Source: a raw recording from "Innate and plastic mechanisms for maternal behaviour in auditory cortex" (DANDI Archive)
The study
Isolated mouse pups emit ultrasonic distress calls, and virgin females can learn to retrieve them while co-housed with a mother and litter. The authors image calcium in excitatory or inhibitory neurons of female auditory cortex during tones, pup calls and calls morphed faster or slower, asking how much call sensitivity is innate and how experience and oxytocin shape it. 'Prototypical' calls have the most common interval between syllables.

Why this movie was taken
NV25, a C57BL/6 virgin, was co-housed and tested for retrieval every 12 h, with imaging at baseline and around first retrieval. This session is 24 h before first retrieval. Prototypical calls were played (the session name lists 71b, j4a and 61f); sound times are not stored. One grey panel: in vivo two-photon imaging of a calcium indicator (type not recorded) in inhibitory neurons; brighter means more calcium, which rises with firing. The clip is 59.14 s, 232 frames about 0.26 s apart, from raw frames 232-465 of 1220. A 3-frame running mean (0.8 s) blurs fast events; light smoothing, fixed contrast, gamma 0.7, enlarged 1.5-fold. Motion and bleaching are uncorrected, so shifts or focus changes can mimic signals. Scale not recorded; the view may be rotated or mirrored.

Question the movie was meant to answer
Do inhibitory neurons change brightness while prototypical pup calls are played at this stage of co-housing, and if so which cells, when and how strongly?

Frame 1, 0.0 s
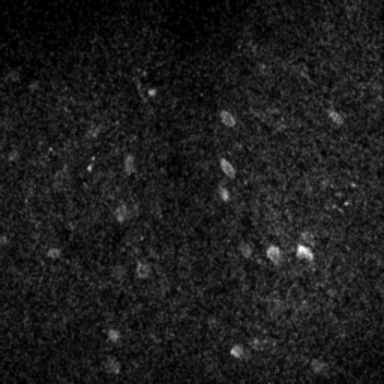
Inhibitory (GABA-releasing) interneurons lie scattered through this patch of auditory cortex. About twenty cell bodies are discernible, well separated, as expected for a minority class; the dim tissue between them presumably holds unlabelled excitatory cells, neuropil and vessels. When sound reaches cortex through the thalamus, excitatory input makes these interneurons fire, and their GABA limits how strongly, how long and how selectively their neighbours respond. Each spike opens voltage-gated calcium channels, and the indicator reports the calcium that accumulates over a burst. In other work, fast-spiking parvalbumin interneurons often give small calcium signals for their firing rate, so modest changes could still matter. The recording asks whether prototypical pup calls recruit this population a day before this virgin first retrieves.

At this moment, the cells differ widely in brightness. Two neighbouring somata stand out, one strongly, while most others are faint. Several show a brighter rim around a dimmer centre, consistent with indicator kept out of the nucleus. The brightest cell may be active already, but higher indicator expression or better focus would look the same, so this frame serves as a baseline. Small bright spots are probably processes or autofluorescent granules, and no call response can be assigned yet.

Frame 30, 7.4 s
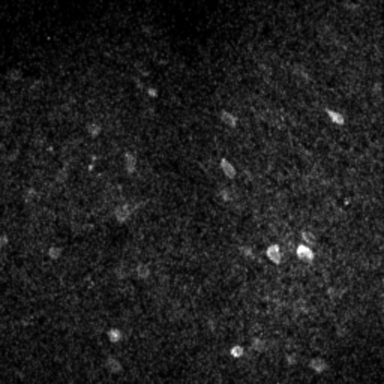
A few interneurons probably fired bursts here while most of the population stayed near baseline. Within the first 1.3 s, three well-separated cells at the lower edge brighten almost together: one on the left, and a neighbouring pair nearer the middle. They then fade unevenly over about 5 s, and the two brighter ones remain above their starting level. Fast calcium entry during spiking, followed by slower extrusion and indicator unbinding, would give this quick rise and slow fall. Their near-synchrony suggests shared excitatory input, perhaps a call, but movement or a spontaneous network event could also supply it.

By 7.4 s a different cell, the spindle-shaped one at the upper right, has brightened, and the dimmer of the two prominent neighbours has recovered from a dip. The brightest cell stays high throughout, favouring strong expression or sustained calcium over a single burst. One cell in the central column fades, which may reflect less firing or a focus shift, since some outlines change too.

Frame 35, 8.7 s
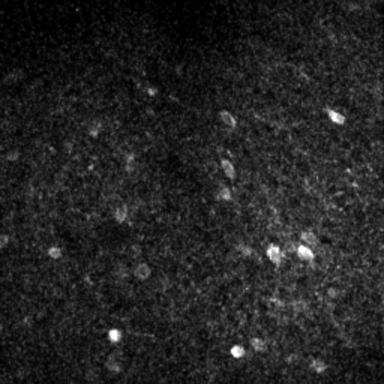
Interneurons and the neuropil around them probably begin to gain calcium together here. Haze between the cells strengthens by roughly a third, mostly on the right side. The same three lower-edge interneurons that rose together at the start brighten again: the left cell about triples, mostly by 7.9 s, the left member of the neighbouring pair climbs alongside it, and the right member doubles later, towards 8.7 s. The spindle-shaped cell at upper right, a small soma at the foot of the central column and a cell at far left also gain signal. Shared excitatory drive, possibly from a call, would raise calcium across such scattered cells and processes within about a second.

A small depth shift may contribute, although the somata scarcely move sideways. The cell touching the brightest soma changes from a rim to a filled profile, which fits a different slice through it. A thin process also appears beside the lower-left cell; a new depth could reveal it, but calcium entering that cell's own dendrite could too. The lower-left cell's strong rise probably includes real calcium entry, but repetition alone does not prove it, because movement can recur as well.

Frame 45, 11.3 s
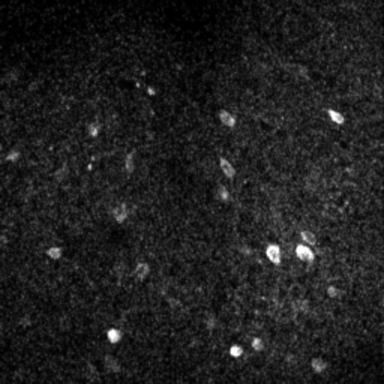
Much of the interneuron population probably gains calcium together here, in the first broad rise of the recording. Haze across the right side peaks near 9.2 s, about 60% above its quiet level, and stays high to about 10.5 s. The lower-left interneuron climbs to nearly four times its level at 6 to 7 s, peaking near 10.2 s. The left of the two prominent neighbours gains about 40% between 8.7 and 10.8 s and its brighter partner about half that. The upper cell of the central column, a small soma below the prominent pair, a far-left cell and an upper-left cell each about double or more, the last two by 10 to 10.8 s. Such scattered, slightly staggered recruitment fits shared excitatory input, a change of arousal state, or both.

A depth change is mixed in, since by 11.3 s the left prominent cell shows a dark centre, probably its indicator-poor nucleus, and the cell touching the brightest soma is a clear rim again. The somata move little sideways, however. The haze thins by 11.3 s while the somata stay bright, as expected if calcium in fine processes clears faster than in cell bodies. Without sound times, this rise cannot be called a call response.

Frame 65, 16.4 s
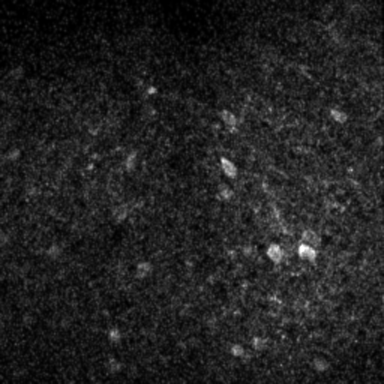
Most interneurons lose signal here, probably from calcium clearing after the broad rise, combined with another shift in depth towards the end. The left of the two prominent neighbours drops first, mainly between 12.0 and 13.1 s. Its dark nuclear centre disappears as it does so, so a different slice through the cell explains part of the fall.

Two lower-edge interneurons then go against the trend. The right cell of the pair nearly doubles from 12.3 s and stays high to 14.6 s, and the lower-left cell, well apart from it, also recovers by about half between 12.8 and 13.8 s. The left cell of the pair, right beside the first, barely changes. A second burst in a subset of the trio fits this, with input shared by two distant cells but not by the nearest neighbour. All three fade by 15.6 s as the somata begin to shift together, so that joint drop cannot be credited to calcium clearance alone.

By 16.4 s the spindle-shaped cell has gradually dimmed, whereas the middle cell of the central column brightens and fills in. Fine processes emerge nearby, including one running toward the prominent pair. The tissue displacement makes a new depth a likely cause of this mixture, although active neuropil could contribute; no call response is separable.

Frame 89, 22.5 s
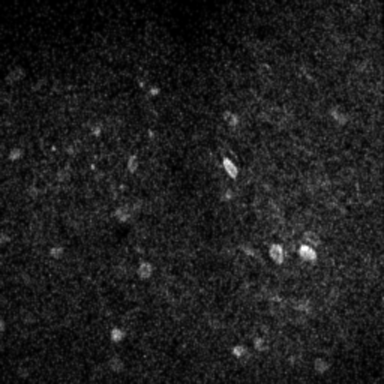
The middle interneuron of the central column gives the best candidate here for a burst of firing. It dims to a rim around a dark nucleus by 19.5 s, strengthens at 20.5 s, peaks as a filled profile at 21.5 s and partly falls by 22.5 s. The cells above and below it weaken during that rise, while the two prominent neighbours change little, so the drive looks cell-specific rather than shared. However, its change from rim to filled profile also allows for a shift in depth.

Between-cell haze and small puncta on the right also peak around 20.5 to 21.5 s, perhaps from active neuropil, then thin by 22.5 s. At that point the left prominent cell regains its dark nuclear centre and the cell touching the brightest soma is again a clear rim, much as at 11.3 s. The tissue has probably returned to a similar depth, which strengthens the case for recurring movement. Brief gains in two left-side cells near 19.5 s and the spindle-shaped cell's later fade remain ambiguous, and none can be tied to a call.

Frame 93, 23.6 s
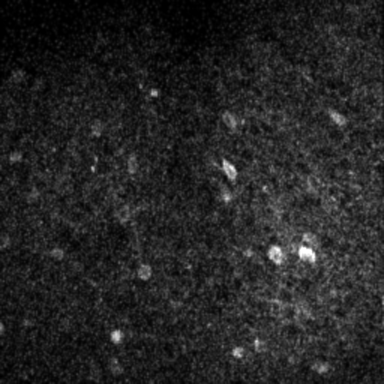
The neuropil around the two prominent interneurons probably became more active here, while the imaging plane also moved. Haze and small puncta strengthen by about half across the right side, mainly from 23.0 to 23.6 s, and the prominent pair brightens modestly with them. Interneuron dendrites and axons fill this tissue, so shared excitatory input could raise calcium in processes and somata together. A similar haze peaked between 2 and 3 s earlier, so such input, if real, may recur.

Part of the population follows. The spindle-shaped cell and the small soma at the foot of the central column about double, a soma near the right end of the lower edge and the cell touching the brightest soma also gain, and the lower-left interneuron strengthens by about a third. The left-side somata mostly do not. The middle cell of the central column, still clearing its earlier rise, dips and then partly recovers as a process emerges from its upper end, and a thin process appears above a left-central soma. The somata shift slightly together, so new depth contributes to these outlines. No call response is separable.

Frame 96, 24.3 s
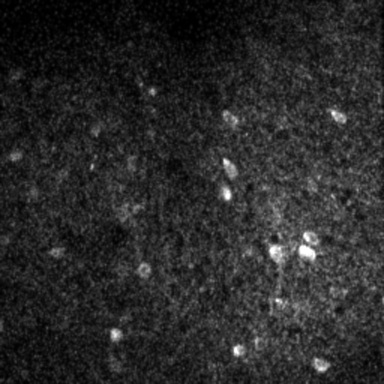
Several interneurons and the neuropil probably gain calcium together here, while the tissue also moves to a new depth. Within 0.7 s the small soma at the foot of the central column, the cell touching the brightest soma and a soma near the right end of the lower edge each at least double, the spindle-shaped cell gains about 40%, and haze on the right side rises by a further quarter. A shared excitatory volley would recruit cells this far apart at once, whereas a focus change would usually favour some and dim others.

Movement still shapes what is seen. Most somata shift slightly together, and the touching cell goes from a vague patch to a sharp rim around its dark nucleus. The left prominent cell reveals a thin process, probably a dendrite, running to a bright spot that could be a branch point or another fibre; new depth or calcium in the process would both expose it. A dark round gap above that cell may be an unlabelled soma or a small vessel.

Not every cell joins. The middle cell of the column dims and loses its side process, and in the lower-edge pair the left cell brightens while the right fades slightly. No call response is separable.

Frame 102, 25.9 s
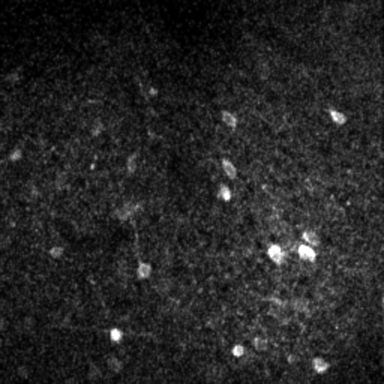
Calcium probably rises across much of the inhibitory population here, in the broadest and strongest event so far. Haze on the right side peaks near 24.8 s at just over twice its level at 22.8 s, and the quieter left side gains by about half. The prominent pair brightens and fills in with it, peaking around 25.3 s. The lower-left interneuron and the left-central rimmed cell each about double by 25.3 to 25.6 s, a far-left soma doubles by 25.3 s, and a soma near the right end of the lower edge, the small soma at the foot of the central column and the cell touching the brightest soma stay high. Such widespread recruitment fits strong shared excitation, from sound, arousal or body movement, and the GABA released would restrain neighbours broadly rather than selectively.

The cells are not uniform. The middle central-column cell and the right cell of the lower-edge pair do not rise, so the event is not a simple brightening of the whole picture. Depth contributes too: the left prominent cell's descending process is lost by 25.9 s, and thin processes sharpen beside the lower-left and left-central cells, although calcium in those dendrites would also reveal them. By 25.9 s the haze has thinned while most somata remain bright, as lingering somatic calcium would. Without sound times, no call response is separable.

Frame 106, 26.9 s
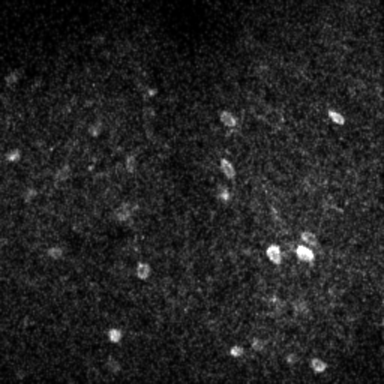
Calcium is probably clearing after the broad rise, while the optical section also drifts. The small soma at the foot of the central column loses over 40% of its signal from 25.9 to 26.9 s, and the lower-left interneuron, the left cell of the lower-edge pair and the cell touching the brightest soma lose about a quarter to a third. Haze thins by about a fifth over the same second. Firing that ends together, followed by extrusion and indicator unbinding, would give such a joint decline at differing rates.

The somata drift slightly together, so depth must share the credit. The left prominent cell regains its dark nuclear centre, and the left-central cell, now a clear rim, loses its ascending dendrite-like process by about 26.4 s. A different oblique process emerges above the prominent pair as the one below it fades. The lower-left cell's flanking processes disappear as it dims, through defocus or through their own calcium clearing.

Some cells do not follow the decline. The far-left soma brightens, and the brighter of the prominent pair holds its level despite thinner surrounding haze, so continued firing, lingering calcium or high expression is possible. No call response is separable.

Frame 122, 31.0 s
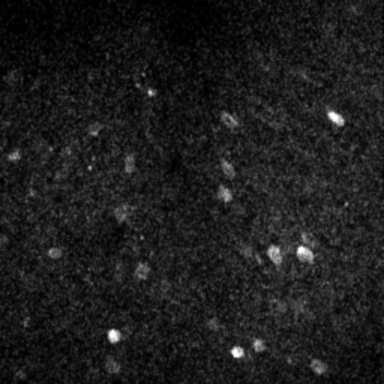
The spindle-shaped interneuron and the lower-edge trio probably gained calcium here, with a weaker, broader rise around 30 s. The spindle-shaped cell climbs to the highest level it has reached, near 28.4 s and again at 30.0 to 30.5 s, with its pointed outline preserved. The right cell of the lower-edge pair about triples from 28.7 s to a peak near 30.0 s and loses some 40% by 31.0 s, while its partner and the lower-left cell each gain more than half and stay bright. A rimmed soma at far left more than doubles by 29.4 s, and haze strengthens slightly. The trio has strengthened together before, so these cells may share excitatory drive or sit where tissue movement affects them alike.

The central column shows that movement directly. Its middle cell blurs and the small soma below broadens at 28.9 s; both sharpen again by 29.7 to 30.2 s, then return to the blurred state by 31.0 s. The left and middle-left members of the trio stay bright through this reversal, which modestly favours lingering calcium.

The prominent pair dims mostly between 28.2 and 28.9 s, regains part of its signal around 29.4 to 30.5 s and dims again by 31.0 s. Calcium changes may contribute, but the touching cell's lost rim points also to a new depth. No call response is separable.

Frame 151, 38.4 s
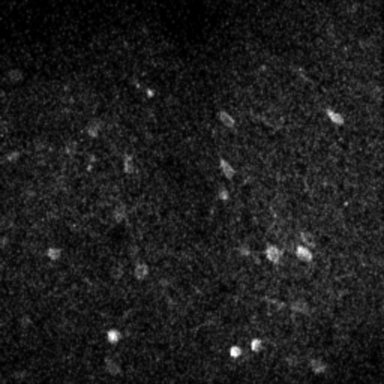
The right cell of the lower-edge pair probably gained calcium while the lower-left interneuron lost it, so shared drive no longer explains the trio well. The lower-left cell drops by 32.3 s, stays low to about 34.8 s and partly recovers by 37.1 to 38.4 s. The right cell of the pair instead climbs from 32.3 s to a peak near 34.8 s and remains above its starting level, while its partner changes little. Separate bursts could do this, but so could tissue tilt that brings one soma into focus as another leaves.

Movement is evident in the central column: the small soma at its foot shrinks to a spot by 32.3 s and stays so, as the middle cell sharpens into a pointed profile, briefly rimmed at 34.8 s. The spindle-shaped cell dims to 33.5 s and recovers incompletely, which calcium clearance or defocus could explain. By 38.4 s the left prominent cell shows its dark nuclear centre, and fine processes lie beside and below it, again favouring a new depth. No call response is separable.

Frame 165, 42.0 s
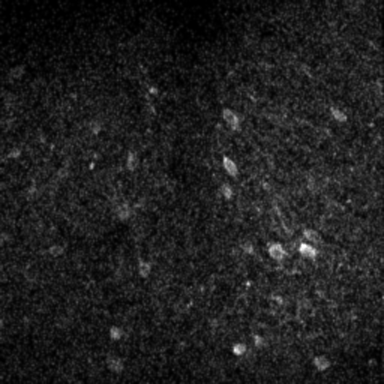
The tissue has most likely moved to another depth, and this explains most of the signal lost by several interneurons. The lower-left cell and the lower-edge pair fade mainly after 40.2 s, the right cell of the pair more than the left. The spindle-shaped cell and a rimmed soma at far left also dim, the latter more gradually. Calcium extrusion after earlier bursts could contribute, but the somata drift together from about 40.7 to 42.0 s while these cells fade.

By 42.0 s the left prominent cell regains a clearer dark nuclear centre, its touching neighbour's rim sharpens, and an oblique process, probably a dendrite, emerges above the pair. A similar process appeared at 26.9 s, when the lower trio also lost signal, so the trio's brightness seems to depend on depth; this weakens my 31.0 s case for lingering calcium. The middle central-column cell brightens and sharpens late, from firing or better focus. The brightest cell stays high. No call response is separable.

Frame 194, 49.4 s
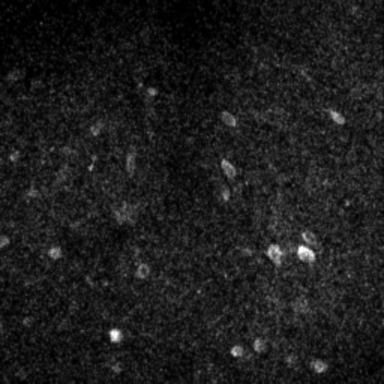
Two interneurons probably fired separate bursts in this interval. A narrow left-central soma, quiet until now, brightens from about 46 s, reaches two to three times its level near 47.1 s and falls by 48 s, keeping its elongated rim. The lower-left interneuron dims over that same time, then about triples between 48.4 and 49.2 s, and holds to 49.4 s. It had also brightened at 44.5 to 45.6 s, but that rise came as the tissue settled at a new depth, so it is ambiguous: the oblique process above the prominent pair vanishes and a left-central rimmed soma sharpens. During the two later rises the somata hardly shift, and the prominent pair, the rimmed soma and the rim touching the brightest cell keep nearly the same outlines. Rises confined to single somata fit spike-driven calcium entry better than movement, and my 42.0 s view that the trio's brightness depends on depth is too broad for the lower-left cell.

Its lower-edge partners do not join the jump, arguing against drive shared by the trio, though a rimmed soma at far left gains modestly with it. Around 43.5 to 44 s haze, the brightest cell and several left-side somata rise together while the tissue is still moving, so that earlier event stays mixed. Without sound times, neither burst can be tied to a call.

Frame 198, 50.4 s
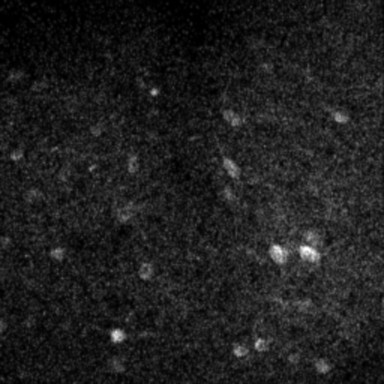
The lower-left interneuron is probably clearing calcium after its burst. Its signal eases by 49.9 s and falls further by 50.2 s, while the prominent pair and the rimmed cell touching it still keep similar outlines. A decline that begins before any large movement fits calcium extrusion and indicator unbinding, and modestly supports the burst proposed at 49.4 s. The cell remains among the brightest.

The lower-edge pair diverges as before: the right cell gains on one side from about 49.9 s while its partner weakens. The one-sided gain suggests a new slice through the soma as much as firing.

Between 50.2 and 50.4 s the tissue clearly moves. Somata shift together, the touching cell loses its rim, the left prominent cell's dark nuclear centre fills in, and the spindle-shaped cell becomes blunter. Haze rises around the pair at the same moment, so a neuropil response cannot be separated from the new depth, nor can a call response.

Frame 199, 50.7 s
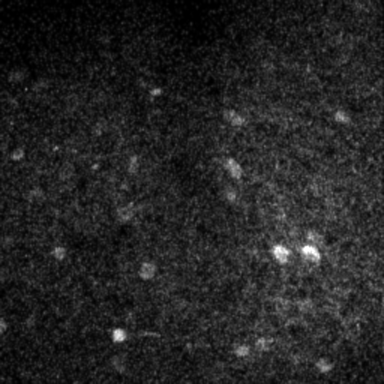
The prominent pair and the neuropil around it probably gained some calcium together, but the tissue was still moving to a new depth, so firing is not established. Both somata brighten as haze and fine puncta strengthen across the right side, continuing the rise that began by 50.4 s. Shared excitatory input to interneuron somata and processes could do this, and the pair and haze also rose together near 23.6 and 25.0 s. Out-of-focus neuropil signal could also add to the somata.

The evidence for movement is stronger. Most somata shift slightly together, the brightest cell becomes a crescent over a dimmer lower part, and the rimmed left-central soma fills in. A thin process, probably an axon or dendrite, sharpens beside the lower-left interneuron, which stays bright, so its calcium clearance can no longer be followed cleanly. The spindle-shaped cell and the right cell of the lower-edge pair fade, more likely through defocus than calcium extrusion in 0.3 s. No call response is separable.

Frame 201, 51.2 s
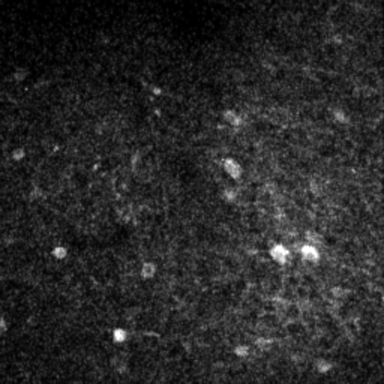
Interneurons on both sides of the field probably gain calcium with the neuropil, but the optical section is still moving through the tissue. Haze on the right side peaks at 51.2 s, nearly twice its level a second earlier. The lower-left interneuron gains a further quarter or so and passes its 49.4 s level, so its calcium is no longer clearing; fresh firing would explain this, with its neighbouring process unchanged. A small soma left of the left-central rimmed cell more than doubles, and the middle central-column cell strengthens steadily. The left prominent interneuron brightens and fills through 50.9 to 51.2 s, and faint processes, probably dendrites, emerge beside and below it. Spikes spreading back into dendrites could raise calcium in soma and processes together, as could better alignment with the focal plane. Its brighter neighbour remains a crescent over a dim lower part, probably its nucleus, and gains little.

Elsewhere the outlines favour a depth change. The left-central soma shrinks back to a sharp rim, a new spot appears below the upper-left cell, the right cell of the lower-edge pair flattens into a streak, and the spindle-shaped cell fades further. Movement and neuropil activity coincide here, so neither can be excluded as the cause. No call response is separable.

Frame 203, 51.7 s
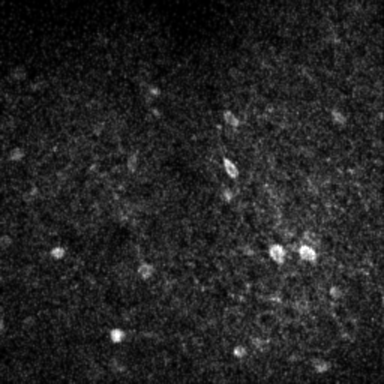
The optical section is still moving through the interneurons, and this probably accounts for most of the change. The left prominent soma regains a dark nuclear centre by 51.5 s while its rim stays bright. The brightest cell fills from a crescent into an oval by 51.7 s. Calcium clearance would dim a soma rather than uncover its nucleus, so I now trust the left cell's calcium gain proposed at 51.2 s less.

The middle central-column cell narrows to a pointed rim around its nucleus, with a fine process, probably a dendrite, leaving its upper end, so its continued strengthening also looks partly like focus. Somata drift back together, and a round soma emerges below the pair as the haze thins by about a quarter.

The lower-left interneuron holds its renewed high level, peaking near 51.5 s, while its neighbouring process fades, and the small soma left of the rimmed cell peaks at the same moment. Their joint timing suggests renewed firing with calcium still high, although returning focus is possible. The left cell of the lower-edge pair becomes brighter and more compact as its partner breaks up, again consistent with depth. No call response is separable.

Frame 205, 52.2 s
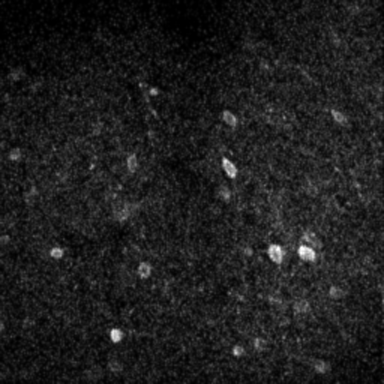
The tissue has most likely settled at a depth where many interneurons are cut through their nuclei, so the changes mostly reveal cell structure rather than firing. By 52.2 s the left-central soma and a brighter cell to its left are clear rims, the upper cell of the central column shows a dim centre, and the spindle-shaped cell regains its pointed outline. A thin beaded process, probably an axon or dendrite, sharpens beside the upper-left cell. The small soma at the foot of the column blurs as neuropil haze thins by about a quarter; quieter processes could contribute to that thinning.

Calcium clearance probably accounts for some of the fall. The lower-left interneuron dims by about a sixth and the rimmed cell left of centre by about a quarter, both after their joint peak near 51.5 s. The profile touching the brightest soma partly returns, as at 42.0 s, when the lower-left interneuron had faded; if the depths match, its brightness now favours calcium remaining from that recent rise. The left cell of the lower-edge pair weakens. The prominent pair stays bright without a clear new rise, and no call response is separable.

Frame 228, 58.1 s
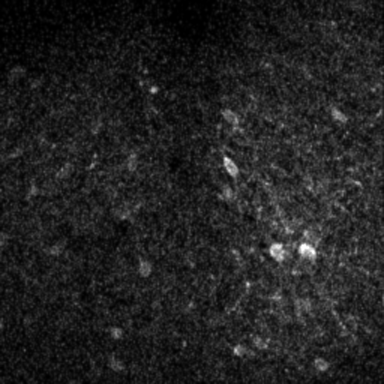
The right cell of the lower-edge pair probably fired two bursts. It strengthens from 53.3 s, peaks near 54.0 s at almost three times its earlier level, dips by 54.5 s, peaks again at 55.3 s and falls by 56.1 to 57.1 s, while the prominent pair and their touching rimmed neighbour keep similar outlines. Its own profile does change from a faint ring to a filled one, so some focus shift remains possible. An upper-left cell rises severalfold over 53.3 to 55 s, and the left cell of the lower-edge pair gains moderately, so the input may be partly shared.

The lower-left interneuron halves by 54.8 s, probably through calcium extrusion, then recovers by nearly half at 55.3 s, together with its partner's second peak, before fading to a low level by 57.3 s. The two cells thus diverge at the first peak and coincide at the second.

By 58.1 s haze and fine processes, probably dendrites and axons, light up around the prominent pair, mostly on the right side, and the middle central-column cell begins to brighten. The neighbour's rim blurs, the left-central rim fills in and the left prominent cell becomes notched, so the tissue also moved. Haze and movement also coincided at 50.4 s; arousal or body movement could shift the brain and excite neuropil together, but depth may contribute. No call response is separable.

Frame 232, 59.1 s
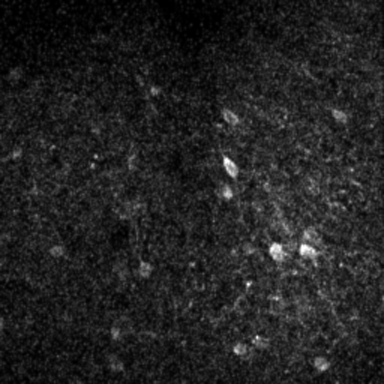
The middle central-column interneuron probably fired a burst as neuropil around the prominent pair carried brief extra calcium. That cell brightens by about half from 58.1 to 58.9 s, reaching more than twice its level at 57.3 s, and keeps its pointed rim. The cells above and below it also gain: the small soma at the foot of the column about doubles, changing from a vague patch to a compact bright spot, mostly after 58.6 s, so better focus may add to its rise. The column therefore brightens together, with the spindle-shaped cell joining more weakly.

Haze peaks near 58.6 s, when an oblique process above the pair and a long, thin process below it, probably dendrites or axons, stand out, and it thins slightly by 59.1 s. Calcium clearing from processes could do this. The somata hold their position sideways, but outlines show a continuing depth change: the cell touching the brightest soma regains its rim by 58.9 s, the left prominent cell loses its notch, and the left-central soma reveals an ascending process.

The lower-left interneuron stays dim as a lateral process appears beside it, showing that such processes need not accompany its brightening. The rise is thus selective, and no call response is separable.

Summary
Inhibitory interneurons receive excitatory drive, fire, and release GABA that limits how strongly and how long their neighbours respond; the indicator reports calcium that builds up during spiking and clears over seconds. Here about twenty scattered cells showed both single-cell events and broad rises shared with the neuropil. Haze on the right side peaked near 9.2, 21.0, 24.8, 51.2 and 58.6 s, more weakly near 30 and 43.5 s. The largest, at 24.8 s, more than doubled it, and many somata rose with it by 25.6 s, though not all. The lower-edge trio (one left cell and a neighbouring pair) brightened by 1.5 s, around 9 to 10 s and near 30 s; its left cell was brightest near 10.2 s. The spindle-shaped cell peaked at 28.4 to 30.5 s. The clearest single-cell candidates were the middle central-column cell (threefold, 21.5 s), a narrow left-central soma (two- to threefold, 47.1 s), the lower-left cell (threefold, 48.4 to 49.2 s, with a second rise at 51.5 s) and the right cell of the pair (54.0 and 55.3 s). Depth shifts exposed nuclei and processes throughout, so focus adds to many changes. The brightest cell stayed high, perhaps through strong expression.

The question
The movie answers this partly. Interneurons probably do change calcium during the session, commonly by two- to fourfold against their surroundings, both on individual schedules and in broad events near 9 to 10 and 25 s. Whether calls caused them is not shown: sound times are missing and there is no silent comparison. Two recordings from other mice in this dataset brighten across the field every 10.2 s, at the same point of a 40-frame cycle counted from the start of recording, probably the sound schedule. If the same schedule ran here, sounds would begin near 2.0, 12.3, 22.5, 32.8, 43.0 and 53.2 s. Neither the field nor any cell follows that timing more than chance would allow, although the 25 s event starts soon after 22.5 s and the right lower-edge cell rises after three of the six times. So there is no sign of a reliable, repeated call response here, with only six presumed presentations and an inferred schedule. One session also cannot show an effect of co-housing.

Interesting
1. The spindle-shaped cell, the lower-left cell and the left cell of the pair, far apart, rise and fall together over much of the clip (correlations about 0.65 after correcting sideways shifts), gaining signal by 8.7 s, bright near 30 s and faded by 42.0 s. They may share an interneuron subtype or a slow, state-dependent input. Confidence is low to moderate, because tissue tilt could link them and the 49.4 s burst was not shared. Correlating motion-corrected traces, with a calcium-insensitive marker, then identifying subtypes, would test it.

2. Neuropil haze and tissue movement are only partly linked. They coincide near 51 and 58 s, but haze rose by 60% near 9 s with little sideways shift, and the large shift near 42 s brought only modest haze. Real neuropil calcium is therefore likely in some events. In mice, tones themselves can trigger whisker twitches and small body movements (PMC13326863), and arousal raises some auditory cortical somatostatin cells and lowers others (PMC10216262), so sound, movement and state could all act. Confidence is moderate that haze is not movement alone, low for its cause. Recording locomotion, pupil size and sound times alongside a structural channel would separate these.

3. The lower-left cell began to fall after its 49.4 s burst, rose again to a higher level at 51.5 s, then dimmed with another small rise at 55.3 s. Repeated firing explains this better than one burst with slow clearance, though the tissue moved during the second rise. Confidence is moderate for the first rise, low for the second. Cell-attached recording during imaging would test it.

